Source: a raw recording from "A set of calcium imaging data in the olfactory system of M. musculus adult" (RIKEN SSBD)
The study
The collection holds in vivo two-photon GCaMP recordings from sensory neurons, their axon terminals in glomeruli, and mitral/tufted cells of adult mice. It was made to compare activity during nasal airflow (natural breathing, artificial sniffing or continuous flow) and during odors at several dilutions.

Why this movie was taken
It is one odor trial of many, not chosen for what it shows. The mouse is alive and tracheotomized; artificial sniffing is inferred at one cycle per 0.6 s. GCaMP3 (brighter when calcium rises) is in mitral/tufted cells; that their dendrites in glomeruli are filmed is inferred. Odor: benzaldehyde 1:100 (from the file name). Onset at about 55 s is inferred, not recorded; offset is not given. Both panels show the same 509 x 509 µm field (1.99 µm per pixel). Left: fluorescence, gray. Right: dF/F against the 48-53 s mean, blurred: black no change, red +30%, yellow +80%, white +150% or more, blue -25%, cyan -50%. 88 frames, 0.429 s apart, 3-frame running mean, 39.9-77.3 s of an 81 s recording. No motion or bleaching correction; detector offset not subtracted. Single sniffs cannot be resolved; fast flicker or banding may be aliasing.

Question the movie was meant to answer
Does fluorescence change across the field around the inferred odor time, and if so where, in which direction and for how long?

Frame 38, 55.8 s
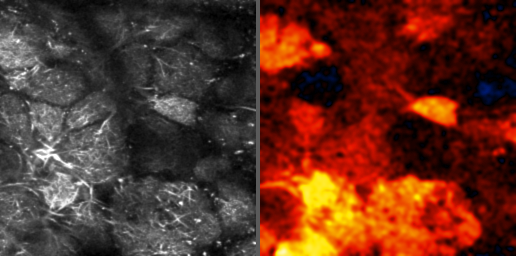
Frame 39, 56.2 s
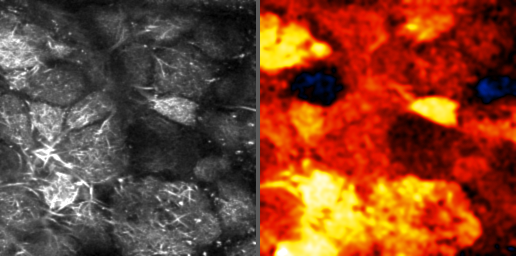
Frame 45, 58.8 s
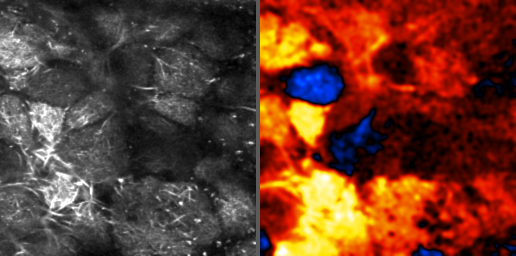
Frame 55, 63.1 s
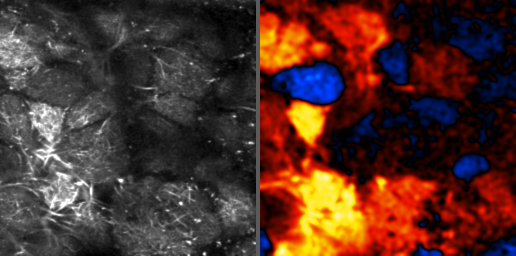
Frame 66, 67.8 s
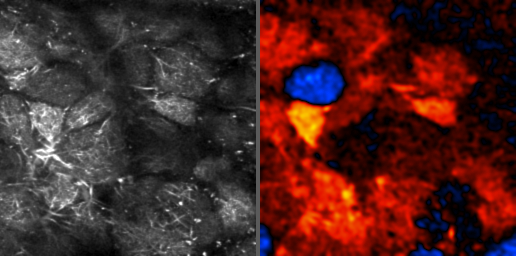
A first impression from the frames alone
One whole glomerulus is suppressed for about 20 s between two strongly excited neighbours and outlasts them. Seen: from about 56 s its GCaMP3 falls along its own outline, reaching about -20% by 57.1 s. It stays near -20 to -25% to the end, although the far-corner neighbour is near baseline by 68.3 s and the wedge-shaped one by about 76.4 s. The earlier notes report the same in two repeat trials. Established: periglomerular and short-axon cells inhibit neighbouring glomeruli, and odors can also suppress sensory axons. Inference: if only ongoing excitation of these neighbours sustained the inhibition, it should relax as they fade. Persistence suggests a slow inhibitory process, suppressed receptor input, or lost airflow drive. The ongoing activity needed for a 20% drop must also be substantial.

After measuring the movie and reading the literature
Odor quiets one glomerulus beyond the odor response
In three of three odor trials in one living mouse, benzaldehyde made one odor-processing unit of the olfactory bulb dim by about a quarter and nearly lose its sniff-by-sniff rhythm, and it had not recovered when the recording ended about nine seconds after most of the odor response had collapsed, although a neighboring unit still followed the sniff rhythm.

What could not be tested: there is no sensory-axon movie, blank, airflow-off trial or logged stimulus, so cause and site stay open. All counts concern one glomerulus in one mouse, three trials.

The first reader saw one glomerulus dim in benzaldehyde between bright neighbors and stay dim after they faded. The pixels agree in 3 of 3 trials. The structure is about 97 µm across, shows a brief rise at 55.4 s, is down 18-20% at 57.1 s and 26-29% at 60-66 s. It is still 25-27% down at 75-77 s, when the wedge neighbor is at baseline and the corner one below it. Drift, bleaching and blur do not explain it, and each trial starts again from a near-normal level.

Being below baseline late is not special: 36-40% of pixels are more than 10% down at the end. Going down during the odor and staying there is what sets this one apart. Two other regions that dipped during odor came back up after it.

The movie also carries a hidden sniff signal. A 0.6 s sniff sampled at this rate should appear at 0.66 Hz, and a ripple peaks there. In this glomerulus it falls from 2.4-2.6% of brightness to 0.23-0.29% during odor and 0.32-0.50% after, a little above background. Lower brightness alone would leave 1.5-2.0%. Across the field, 46 blocks had the ripple before odor; only 5 lost more than three quarters of it during odor, the same 5 after, and all lie in this glomerulus. The adjacent diagonal glomerulus, back at baseline brightness, keeps its ripple in all three trials, so air was very likely still moving. The frame averaging treats all regions alike and cannot produce this difference.

The best account is that odor removes most of the sniff-driven activity of these tufts and that it does not return within the recording. Part of the signal may be near its floor; if so, flatness says little about whether inhibition is weakening, and the reader's argument against lateral inhibition is weaker than it looks. Suppressed receptor or axon input, lost external tufted drive and slow inhibition remain open. Published dual imaging favors lost drive; an older study argues for a postsynaptic origin and saw juxtaglomerular cells resume firing quickly. Two of three trials show a slight start of recovery, and odor may linger.

Suppressed mitral/tufted glomeruli are well known, including with benzaldehyde. What may be new is the lasting loss of sniff following. The likely source paper and other key papers could not be read.

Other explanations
1. Lateral inhibition sustained by the two named neighbors: depth does not follow them (corner 115% to 1%, wedge 127% to 3%, core steady), but a floored signal could hide weakening inhibition, and bottom glomeruli are still +18 to +22% at 75-77 s. About 20% in all.
2. Slow inhibition outlasting its source (GABA-B, dopamine, feedback): compatible, untested. About 25%.
3. Receptor or axon suppression with lingering benzaldehyde, or lost external tufted drive: compatible, untested; the brief rise (+6 to +14%) is mildly against pure receptor block. About 45%.
4. Airflow stopped: very unlikely, since the diagonal glomerulus keeps its ripple at baseline brightness in 3/3 trials. A change in flow strength, or a general fall in tonic drive after odor, could contribute to the late part: the central glomerulus keeps 37-55% of its ripple and sits at -21 to -25%. About 5%.
5. Bleaching, drift, focus, blood flow: flat baseline, small shifts, sharp border, recovery between trials. About 3%.
6. Display or offset artefact: cannot set the sign or remove the ripple; can change the size. About 2%.
7. Slow GCaMP3 decay: the indicator's decay is much shorter than a flat 20 s (established knowledge).

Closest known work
Nearest opened: PMC11908152, GCaMP6f in mitral/tufted glomeruli of awake mice, benzaldehyde among the odors: whole glomeruli suppressed beside excited ones, consistent over trials, suppression growing with field excitation. Left as possibly new here: near-loss of sniff following during the odor and its absence for about 9 s after the response collapses, with a neighbor still following. The passages I read do not measure this.
PMC8059884 (opened): suppressed mitral/tufted calcium very rarely in glomeruli with excitatory glutamate, and reported as nearly always accompanied by reduced glutamate; suppressive responses were rare in its anesthetized mice (1.8% of pairs); suppression window ends 0.5 s after odor.
PMC3578271 (opened): inhibited glomeruli, and continuously firing juxtaglomerular cells silenced by odor (median -88%) that rapidly resumed firing after odor, unlike here; argues for a postsynaptic origin, which goes against the receptor reading.
PMC13116878 (opened): stable basal glomerular activity partly driven by airflow, allowing decreases.
PMC7335155 (opened): odor antagonism in sensory axons and cell bodies; it concerns mixtures, so it is only indirect support.
PMC3610170, PMC7073388, PMC4672005 (opened): passages returned show no such persistence.
Not in the open collection: PMC6474342 (Economo 2016), PMC7443284. Inagaki 2020 and Iwata 2017 not read.

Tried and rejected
Bleaching and drift as cause. Blur from bright neighbors: wrong sign, bleed-in only makes the fall look smaller at the border. Airflow off: ripple persists elsewhere. Loss of ripple as a result of lower brightness: injected ripple scaled by 0.73 gives 1.5-2.0% against 0.27-0.44% measured. Processing: the 3-frame mean weakens a 0.66 Hz ripple to 0.19 in all regions and times alike, so it cannot remove it from one glomerulus only; projection to one plane and the gray lookup act equally before and after. The excerpt ends at 77.3 s of an 81 s recording, so the true duration is cut off. The right panel's 4 µm blur is far smaller than the structure.
Against me: an earlier draft said the ripple was fully lost; it stays 1.2-2.9 times background. Tail slopes +0.26±0.07, +0.06±0.08, +0.52±0.12 %/s: two of three trials show a slight start of recovery. Other regions are also below baseline late. The draft listed corner, midtop, right-bottom and small right as losing the ripple; none meets the below-25% rule in blocks. In a check the field-median ripple is unchanged after odor (1.13-1.16% against 1.14-1.21%). First script failed on a library import.

